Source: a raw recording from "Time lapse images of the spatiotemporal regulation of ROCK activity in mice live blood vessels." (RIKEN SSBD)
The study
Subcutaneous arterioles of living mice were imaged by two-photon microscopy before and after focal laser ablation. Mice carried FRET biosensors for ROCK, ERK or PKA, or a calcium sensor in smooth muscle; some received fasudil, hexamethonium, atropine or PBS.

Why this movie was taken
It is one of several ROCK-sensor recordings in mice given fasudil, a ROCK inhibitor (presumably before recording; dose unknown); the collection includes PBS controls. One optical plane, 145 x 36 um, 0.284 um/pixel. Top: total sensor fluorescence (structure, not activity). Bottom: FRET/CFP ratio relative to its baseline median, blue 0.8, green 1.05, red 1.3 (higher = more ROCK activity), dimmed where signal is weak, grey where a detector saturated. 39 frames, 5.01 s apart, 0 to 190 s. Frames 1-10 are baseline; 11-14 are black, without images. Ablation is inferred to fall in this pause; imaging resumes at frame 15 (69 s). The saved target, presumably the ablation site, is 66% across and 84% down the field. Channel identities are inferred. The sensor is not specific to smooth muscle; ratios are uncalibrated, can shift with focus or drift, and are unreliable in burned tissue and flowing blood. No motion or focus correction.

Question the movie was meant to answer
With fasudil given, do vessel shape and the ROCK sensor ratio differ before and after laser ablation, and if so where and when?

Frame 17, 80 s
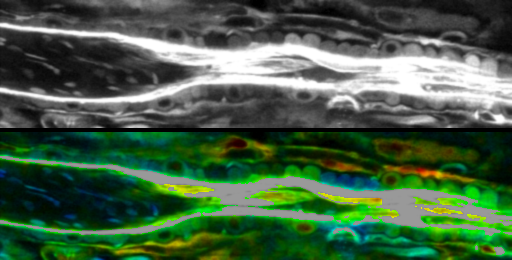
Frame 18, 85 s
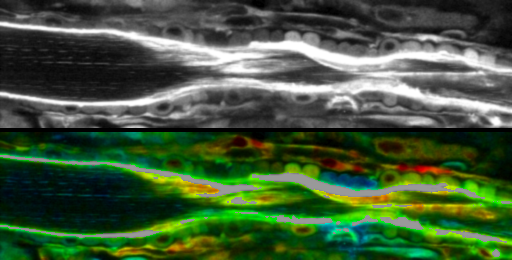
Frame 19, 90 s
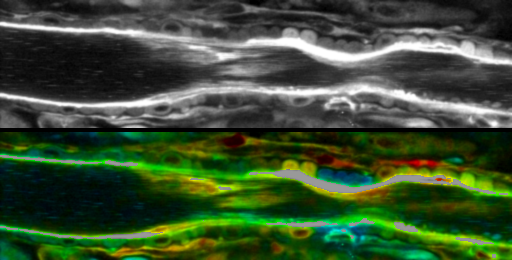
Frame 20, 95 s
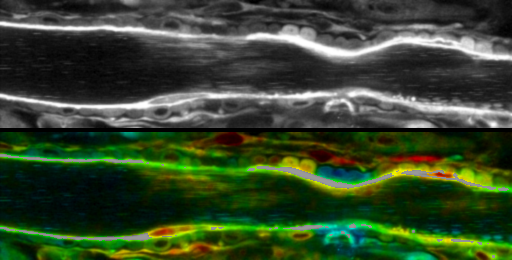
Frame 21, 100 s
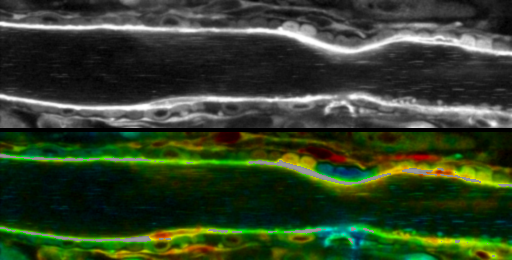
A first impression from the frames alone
The low-ROCK muscle opposite the burn may be the far side of the same wounded, ring-shaped cells. Frames: from 80 s a short row of muscle profiles facing the burn drops below its own baseline, while the immediate neighbours rise by up to about a quarter. The step falls at a cell border, and the patch lies in axial register with the burn. These profiles keep their shape and fluorescence, so they have not simply burst, and they read lower than their neighbours to the end. Knowledge: arteriolar muscle cells wrap around the vessel, so a lengthwise plane can cut one cell on both walls. A two-photon beam normally travels across the image plane, so the opposite wall in this plane need not lie in its path. Inference: the patch may mark a few injured rings seen at their uninjured side, with ATP loss, calcium overload or sensor damage spreading inside each cell. That would explain a sharp, cell-bounded low zone far from the burn better than a diffusing signal. Reduced ROCK activity in intact cells, or a cavitation shock, remain possible.

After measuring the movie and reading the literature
A burn's mark appears across the vessel
After a laser burn on one side of a small artery, four muscle cell profiles in the opposite wall, level with the burn, missed the rise in sensor signal seen in their neighbours and faded; they may be the far sides of the wounded cells, but no cell was traced around the vessel to show it.

The decisive tests are missing: no cell was traced from the burn to the far wall, no dye or dead-sensor test exists, and no PBS recording was tested. What follows is a seen pattern with an inferred cause.

Arteriolar muscle cells wrap around the vessel, so a lengthwise section shows them as round profiles in both walls (established knowledge). Here the burn is in the lower wall. At 70 s the far-wall profiles read alike, 0.91-0.97. Then 4 of 4 tracked flanking profiles rise to 1.14-1.20, while 4 of 4 facing the burn stay at 0.87-0.93. The contrast is mainly a missing rise; their own fall is 0.03-0.05. By about 145 s they are at or above baseline, though at the end still about 0.1 below the flanks. The borders are cell-sharp.

Several observations fit wounded rings. The near wall has a low zone at the same axial position and of similar length, 15-18 um. The lumen there opens late: 59% of baseline in frame 22 against 81% beside it, though it is nearly reopened by frame 39, and another site was equally narrow in frame 19 without a low patch. Contrary to the first reader, the low profiles lose fluorescence, to 0.45-0.59 of the 70-s value, in 4 of 4; flattening may contribute. Adventitia at the same position rises to about 1.3, and endothelium looks high where not saturated, which argues against a shock or diffusing inhibitor.

Repeats are few. Of five other movies opened, 1 is clear: in Fas_13d the opposite profile's rim falls from 0.98 to about 0.90 while others rise to 1.07-1.12. There the fluorescence loss is not specific and the next cell is intermediate. Fas_8c is weak, displaced and noisy. Three cannot test it. Hex_6c shows low oblique strips beside the burn, as circumferential cells would, but its low area also widens. In Fas_11c nearby endothelium also turns low.

Could the display have made it? One plane cannot identify cells in depth, and smoothing, hue conversion, gamma and per-movie scaling affect absolute values. They do not readily explain adjacent, equally dim cells reading 0.9 and 1.2 in one frame. Partial volume could contribute to the late recovery and fading.

I hold the ring-injury reading at about 0.6. Regulated low ROCK in intact cells remains possible, and with fasudil present even the neighbours' rise may not be ROCK. The nearest opened paper, PMC9205398, shows that ablating a pericyte removes fluorescence from its distant processes. What is left as new is the apparent arteriolar, cross-lumen counterpart with a kinase sensor. Practically, muscle opposite a burn should not be assumed to be an unwounded control.

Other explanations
1. Regulated low ROCK, or a failed rise, in intact far-wall muscle; about 0.17. For: small, reversible fall; the cells relax late while neighbours rise on reopening. Against: fluorescence loss; the matching near-wall zone. Not excluded.
2. Cavitation or heat reaching the opposite wall; about 0.1. For: axial register. Against: adventitia farther out, and endothelium nearer as viewed, rise at the same position; sharp borders. Selective vulnerability of muscle is not excluded.
3. Diffusing signal; about 0.03. Against: far zone as long as the near one, with sharp edges. For: widening low area in Hex_6c.
4. Focus, partial volume, colour bleed or dim-pixel bias; about 0.1. For: one plane, smoothing, no motion correction. Against: equally dim cells read high; onset while profiles remain tracked; repeat in Fas_13d.
5. Pre-existing cell difference: not supported; profiles alike at 70 s (0.91-0.97).

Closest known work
Nearest: PMC9205398 (opened, keyword passages): two-photon ablation of single brain pericytes causes total or near-total loss of fluorescence in soma and extending processes 5 min later. Same: a focal laser wound affects a whole mural cell away from the beam. Left as new: an apparent counterpart in arteriolar muscle across the lumen, with a FRET kinase readout and late local relaxation; the cell tracing is missing.
PMC11406265 (opened, passages): two-photon capillary injury followed by constriction upstream. Same: laser wound and constriction. Differs: no opposite-wall or FRET reading in the passages read.
PMC11548655 (opened, passages): RhoKAR ROCK sensor; its abstract reports calcium and ROCK activation in fibroblasts. Differs: no vessel wound in the passages read.
PMC9722793 (opened, passages): FRET necroptosis sensor mouse; different sensor and tissue.
PMC7383902 (opened, passages): review of intravital FRET biosensors; no arteriole ablation in the passages read.
PMC4188025 (not opened, abstract only): smooth-muscle calcium in ear arterioles; no ablation stated.

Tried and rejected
Rejected: 'keep their fluorescence'; 'below own baseline to the end'; low ratio from dimness alone.
Failed or weak: opposite-wall band in Fas_8c is noisy (x 214 varies 0.91-1.09 after ablation; x 230 reads 1.17 in frame 29 and 0.89-0.91 in frames 34-49). In a check wall tracing failed at the right in frame 18 and far right in frames 15-17; frame-18 diameters there were not used.
Counter-measurements: late narrowing is not unique to the burn ring. In frame 19 a second site at x 204-228 was equally narrow (0.39-0.43) without a low patch, but it reopened to 0.81 by frame 22. By frame 39 the burn ring itself was 0.90-0.96 of baseline, so the narrowing is nearly gone. In Fas_13d the next profile, within about 10 um of the burn, was intermediate (rim 0.90 to about 1.0), not sharply normal.
Not run: chance-of-register test (only 2 clear movies), endothelial trace (mostly saturated), PBS control. Folders other5 and other6 were visible on disk but not opened by me; viewing was refused, and I left them alone to respect the five-movie limit.

